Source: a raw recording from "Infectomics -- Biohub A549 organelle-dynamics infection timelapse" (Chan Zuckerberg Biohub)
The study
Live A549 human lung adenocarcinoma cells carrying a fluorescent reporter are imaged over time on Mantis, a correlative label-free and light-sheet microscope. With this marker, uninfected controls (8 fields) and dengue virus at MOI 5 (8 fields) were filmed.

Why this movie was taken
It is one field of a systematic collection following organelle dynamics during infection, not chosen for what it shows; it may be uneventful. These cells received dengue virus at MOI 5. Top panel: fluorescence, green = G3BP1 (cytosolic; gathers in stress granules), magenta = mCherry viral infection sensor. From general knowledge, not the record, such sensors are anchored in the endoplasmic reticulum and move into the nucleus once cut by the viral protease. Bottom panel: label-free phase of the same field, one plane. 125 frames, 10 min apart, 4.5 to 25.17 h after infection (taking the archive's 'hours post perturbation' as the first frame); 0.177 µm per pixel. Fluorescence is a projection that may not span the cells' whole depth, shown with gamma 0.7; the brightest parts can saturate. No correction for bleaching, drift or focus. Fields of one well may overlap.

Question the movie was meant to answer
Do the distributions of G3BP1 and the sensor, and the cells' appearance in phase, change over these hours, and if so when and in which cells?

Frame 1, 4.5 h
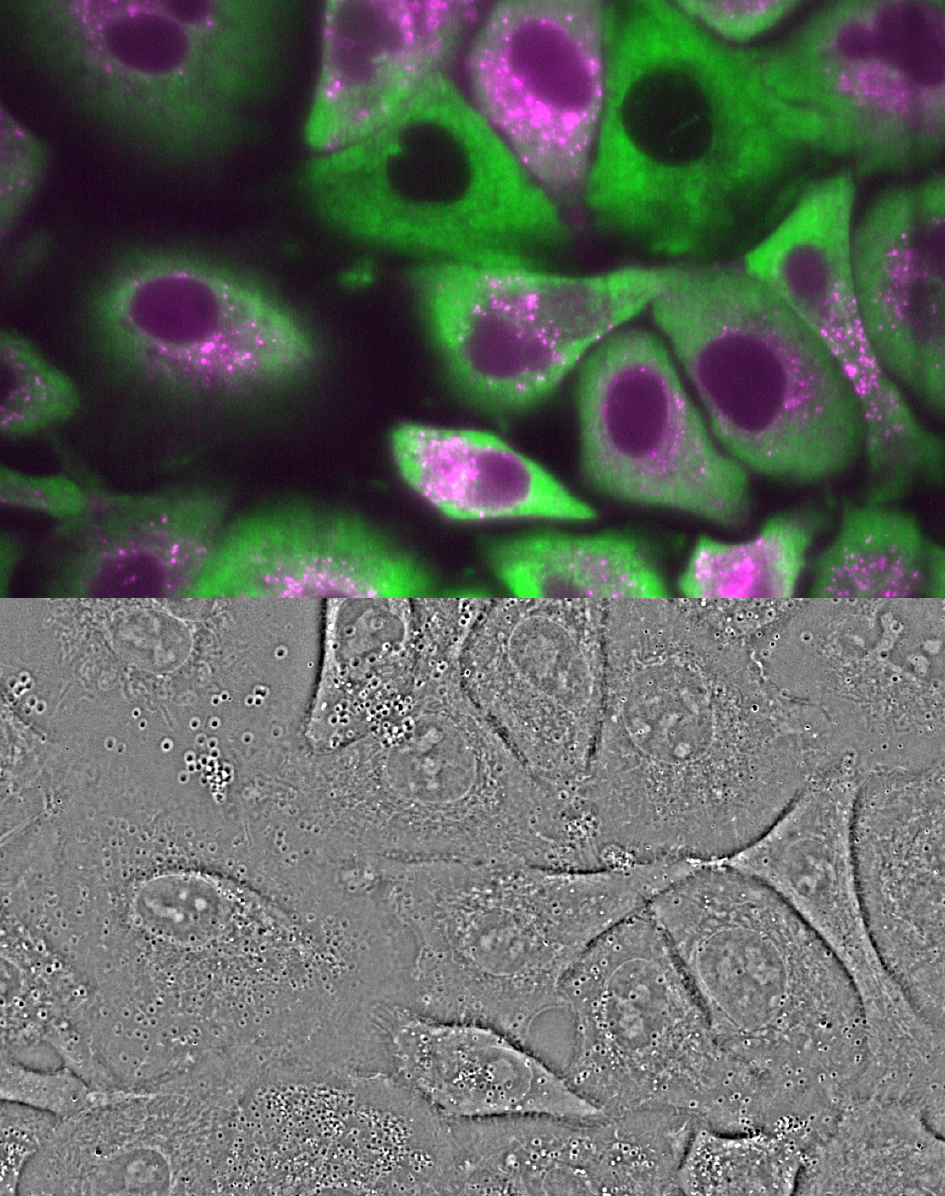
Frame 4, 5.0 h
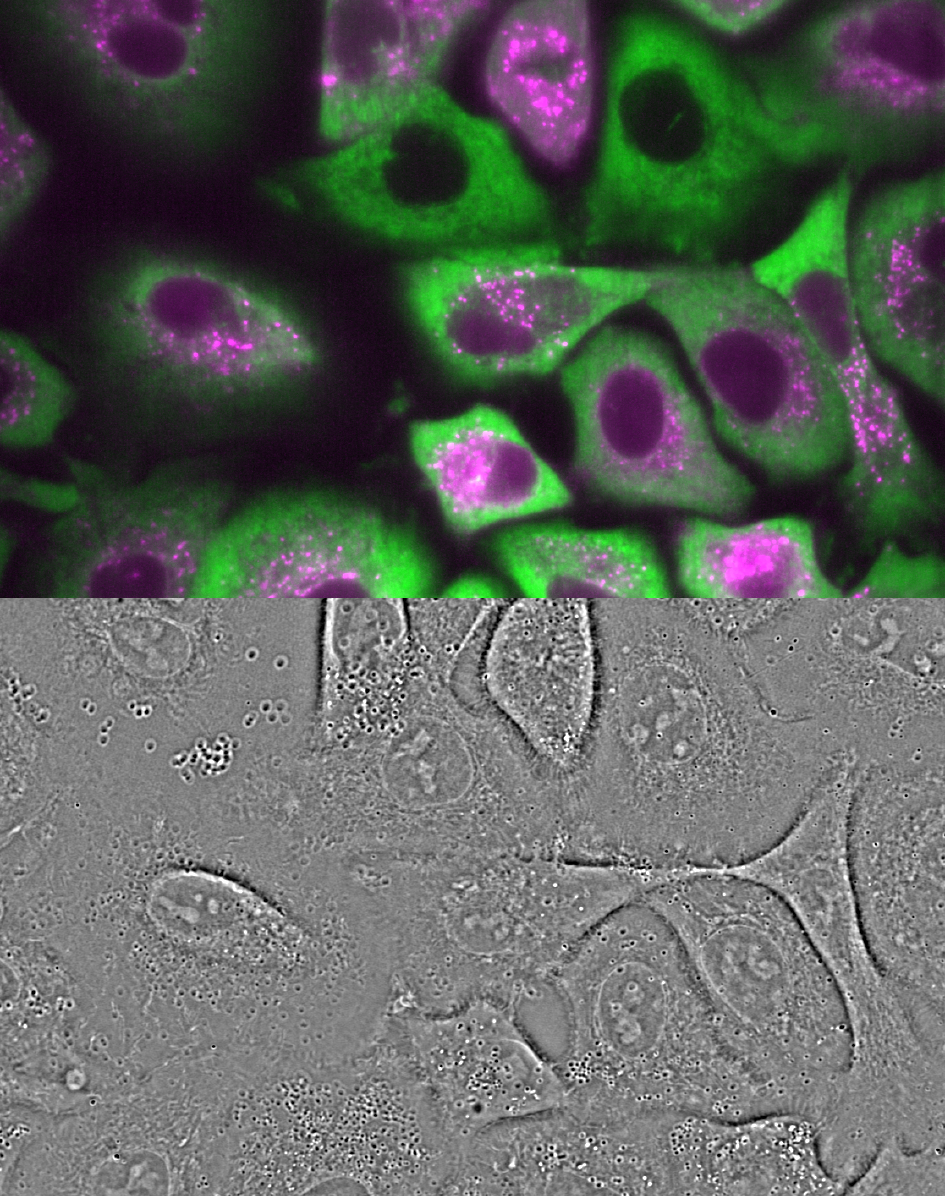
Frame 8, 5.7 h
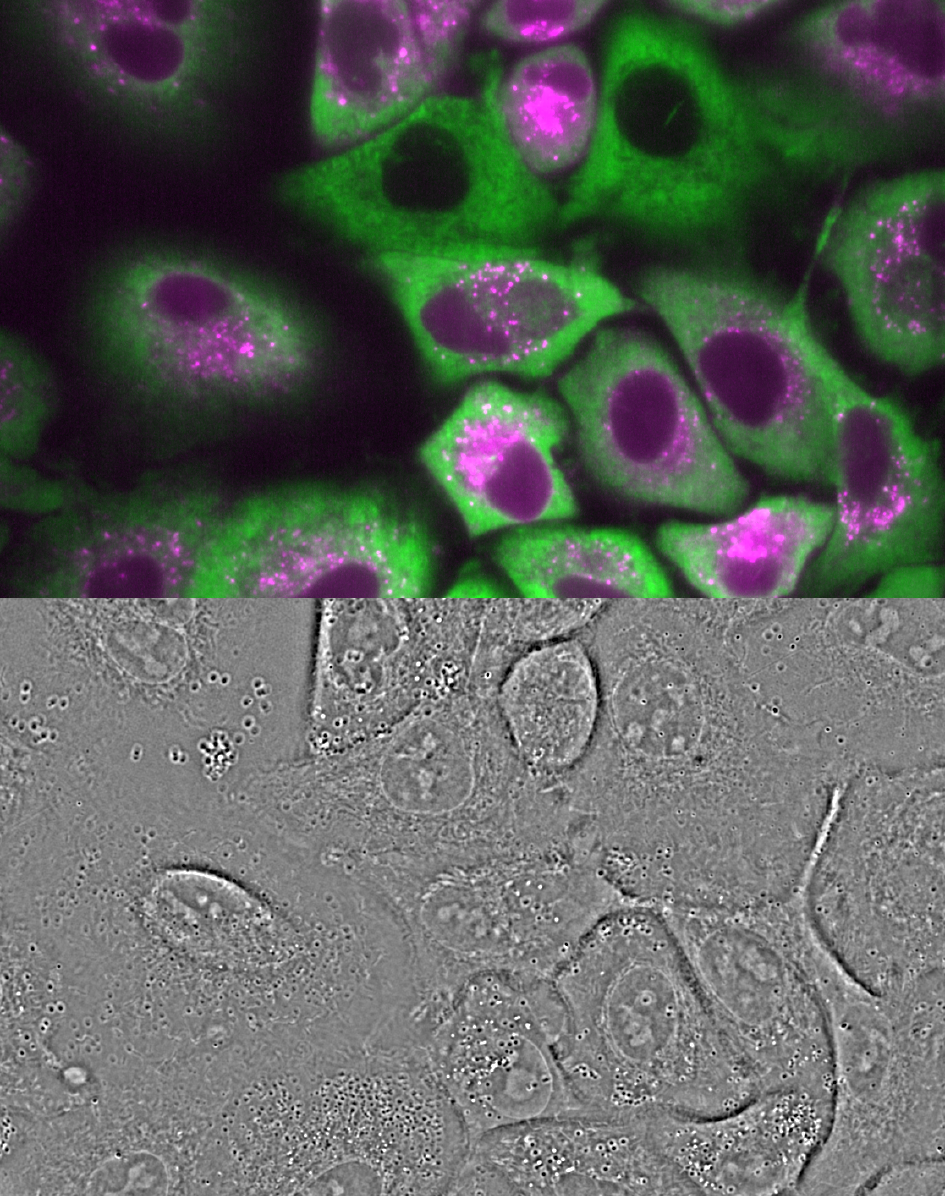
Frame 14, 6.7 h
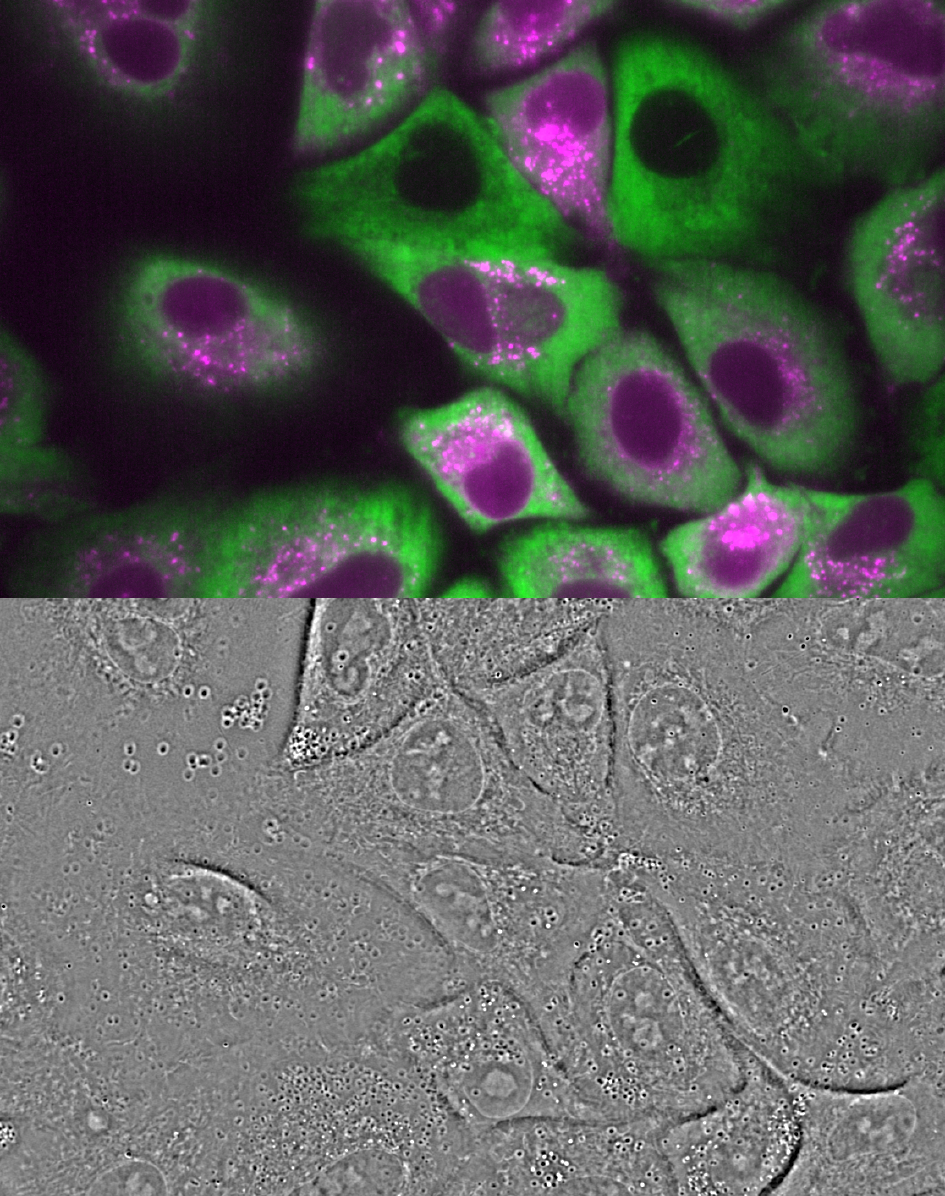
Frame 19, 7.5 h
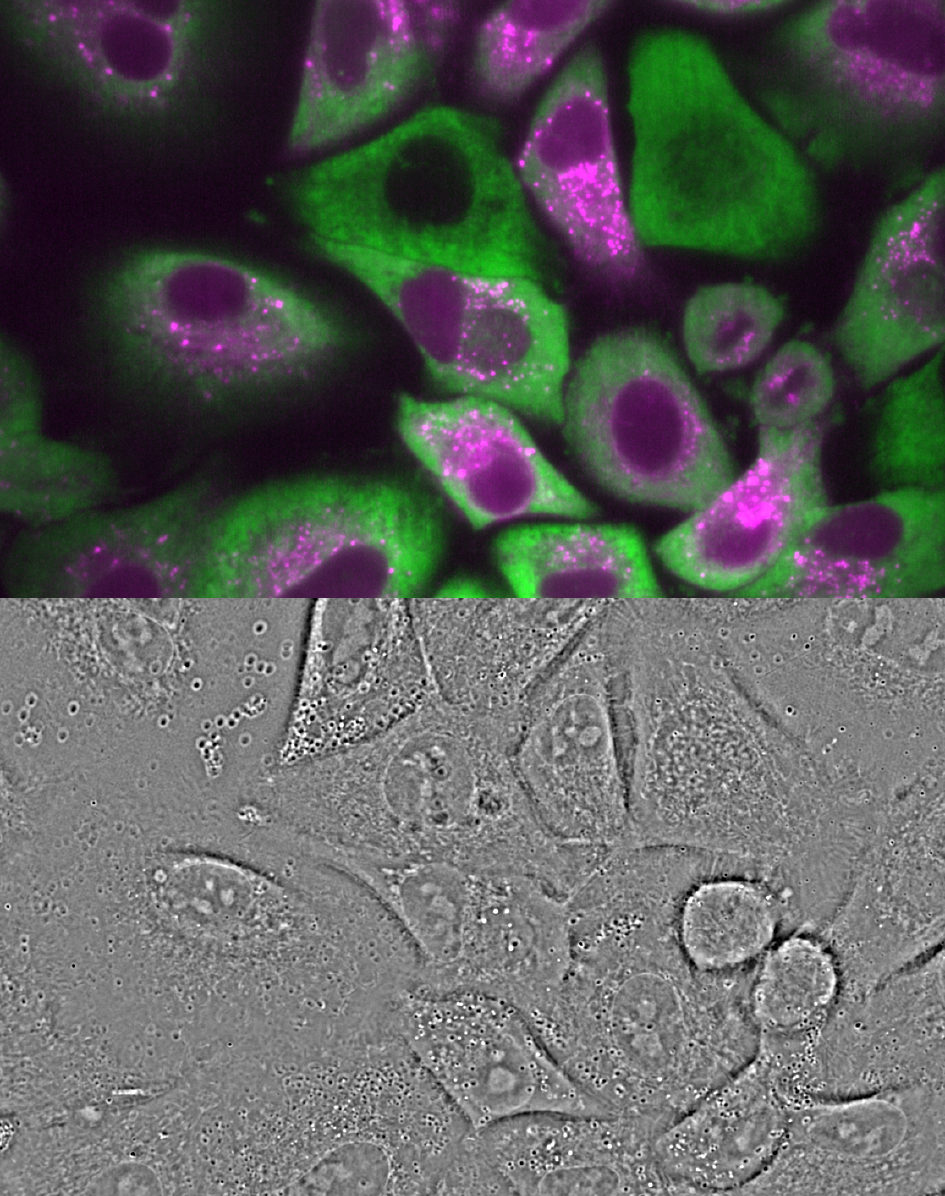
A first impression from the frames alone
A pre-existing round, G3BP1-excluding compartment empties of sensor and then loses its shape before death. Seen: the zone holds sensor haze at 4.5-9.8 h, is ringed by sensor vesicles, darkens between about 10 and 14 h as the nucleus brightens, and contains only a few interior puncta. It stays round to 18.0 h, becomes flattened or wedge-shaped at 18.7-19.5 h, and is hard to find at 19.8 h, before the 20.3 h collapse. Established: overexpressed ER-anchored proteins can stack smooth ER into organised arrays that exclude cytosol. Inference: this may be a sensor-induced ER stack whose anchor is cut by protease, then displaced or dismantled. A large vacuole, an internalised body or a second compartment of the nucleus are alternatives.

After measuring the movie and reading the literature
Cell-centre zone loses dengue sensor as nucleus fills
In one dengue-infected cell, a round patch beside the nucleus that was already there at 4.5 h loses its faint sensor glow while the nucleus gains it; less sharply defined patches in two cells without the sensor, one of them uninfected, suggest an ordinary crowded cell centre, but what the patch is made of was not tested.

No stain, depth stack or source paper can identify the structure, so what follows is a description of one cell with a few hand-picked comparisons.

The central cell has a round area about 14 µm wide beside its nucleus where the cytosolic protein G3BP1 is scarce. It is there at 4.5 h and can be followed to about 19.8 h. Because the fluorescence is a projection, cytosol above or below could supply the remaining G3BP1, so full exclusion in one plane can be neither claimed nor denied. In the single phase plane the area is finely textured, edged by granules, without nucleoli.

The draining is real in this cell. After undoing gamma and subtracting the floor, diffuse sensor in the zone falls from about 180 to about 40 while the nucleus rises from about 170 to over 700. Floor jumps shared by all four movies checked leave no step. Projection could blend zone with overlying cytoplasm, so I cannot say the zone itself, and not the whole ER, is emptied; my cytoplasm ring was contaminated. Loss in the zone equals roughly 20-30% of the nuclear gain.

Three of three chosen infected cells in one well combine falling haze with nuclear filling; zero of one uninfected cell shows nuclear filling. However, the uninfected haze also fell, 858 to 499 with swings, and in one infected cell much of the fall preceded the nuclear rise. Haze loss alone is therefore not specific.

A sensor-built ER stack dismantled by protease is not supported. Two sensor-negative cells, one uninfected, have G3BP1-poor zones cupped by the nucleus; the main zone's sensor is weak; and roundness lasts 4-5 h after draining. Against me, the sensor-negative zones are shallower (about 0.34-0.75 versus 0.24-0.26 of cytosolic level), so a sensor contribution remains possible. An ordinary crowded cell centre is the simplest account, at about 65%.

The late flattening is plain by eye at 19.3-19.8 h but weak in shape measures, and absent from them at 18.7-19.0 h. It follows the arrival, from 18.7 h, of a second nucleus within the same apparent outline; fusion or overlap is unsettled and squeezing is inferred. G3BP1 may rise in the zone slightly earlier, though disc placement could explain this.

The nearest opened paper, PMC9640912, already reports an ER-anchored reporter moving to the nucleus from about 8 h of dengue infection. PMC10754076 and PMC10505911 describe ER-rich perinuclear regions with and without flavivirus. Only the local description is left as new.

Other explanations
1. Sensor-induced organised smooth ER dismantled by protease (first reader): about 12%. For: haze in a round cytosol-poor body, lost as the nucleus fills; deepest zones are in sensor-positive cells. Against: haze is weak (~180, versus 257-858 in juxtanuclear zones of three other cells before nuclear filling), whereas a stack should be bright; 2 sensor-negative cells have shallower zones; roundness outlasts the haze by 4-5 h. Not testable here: EM or ER marker.
2. Filament-rich or aggresome-like cell-centre body: about 10%. Cannot be told from the best account without a stain.
3. Dengue main replication compartment: about 8%. For: perinuclear, 140-170 µm² within the reported 50-300 µm². Against: present at 4.5 h, while these rise from 16 h for Zika; a zone also occurs in an uninfected cell. A later contribution is open.
4. Vacuole, internalised cell or second nucleus: about 5%. Phase shows no nucleoli or refractile wall, but only one plane.
5. Bleaching, focus or contrast as the main cause of the red loss: unlikely, since the nucleus rises in the same channel and the floor steps leave no jump; slower bleaching of haze may add to it, as the uninfected cell suggests.

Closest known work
Nearest opened: PMC9640912 (passages), FlavER, an ER-anchored reporter in DENV-infected U2OS cells whose nuclear translocation begins about 8 h after infection. Same: sensor principle, timing, move to the nucleus. Differs: no round G3BP1-poor zone in the passages read; its separate lumenal ER marker increases.
PMC10754076 (opened, passages): ZIKV/DENV perinuclear main replication compartments, 50-300 µm², ZIKV rising from 16 h. Same: place and size. Differs: present here at 4.5 h; similar zone uninfected; no viral staining here.
PMC10505911 (opened, passages): vimentin and RNF26 hold perinuclear ER and endolysosomes. Same: organelle-rich centre without infection. Differs: no G3BP1 readout or viral sensor in the passages read.
PMC8430881, PMC7804115 (not opened, abstracts): organised smooth ER. PMC3447744 (not opened, abstract): cytomegalovirus assembly compartment beside a kidney-shaped nucleus.
Left as new: only the description that a round G3BP1-poor juxtanuclear zone loses sensor haze in step with nuclear filling, in one cell with two weaker parallels.

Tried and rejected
First automatic nucleus tracking failed; replaced by hand-placed, locally refined centres. Zone/cytoplasm red ratio rejected because the ring included sensor vesicles and neighbours, so zone-specific versus cell-wide draining was NOT established. Nuclear area from the threshold rejected where dark background joined it; a central disc was used. Comparison cells were chosen by eye and measured by hand at 5-16 frames. Not run: prevalence count, uninfected sample of more than one sensor-positive cell, depth check, stains. Searches for reversible organised ER or a G3BP1-excluding perinuclear compartment gave no direct match.

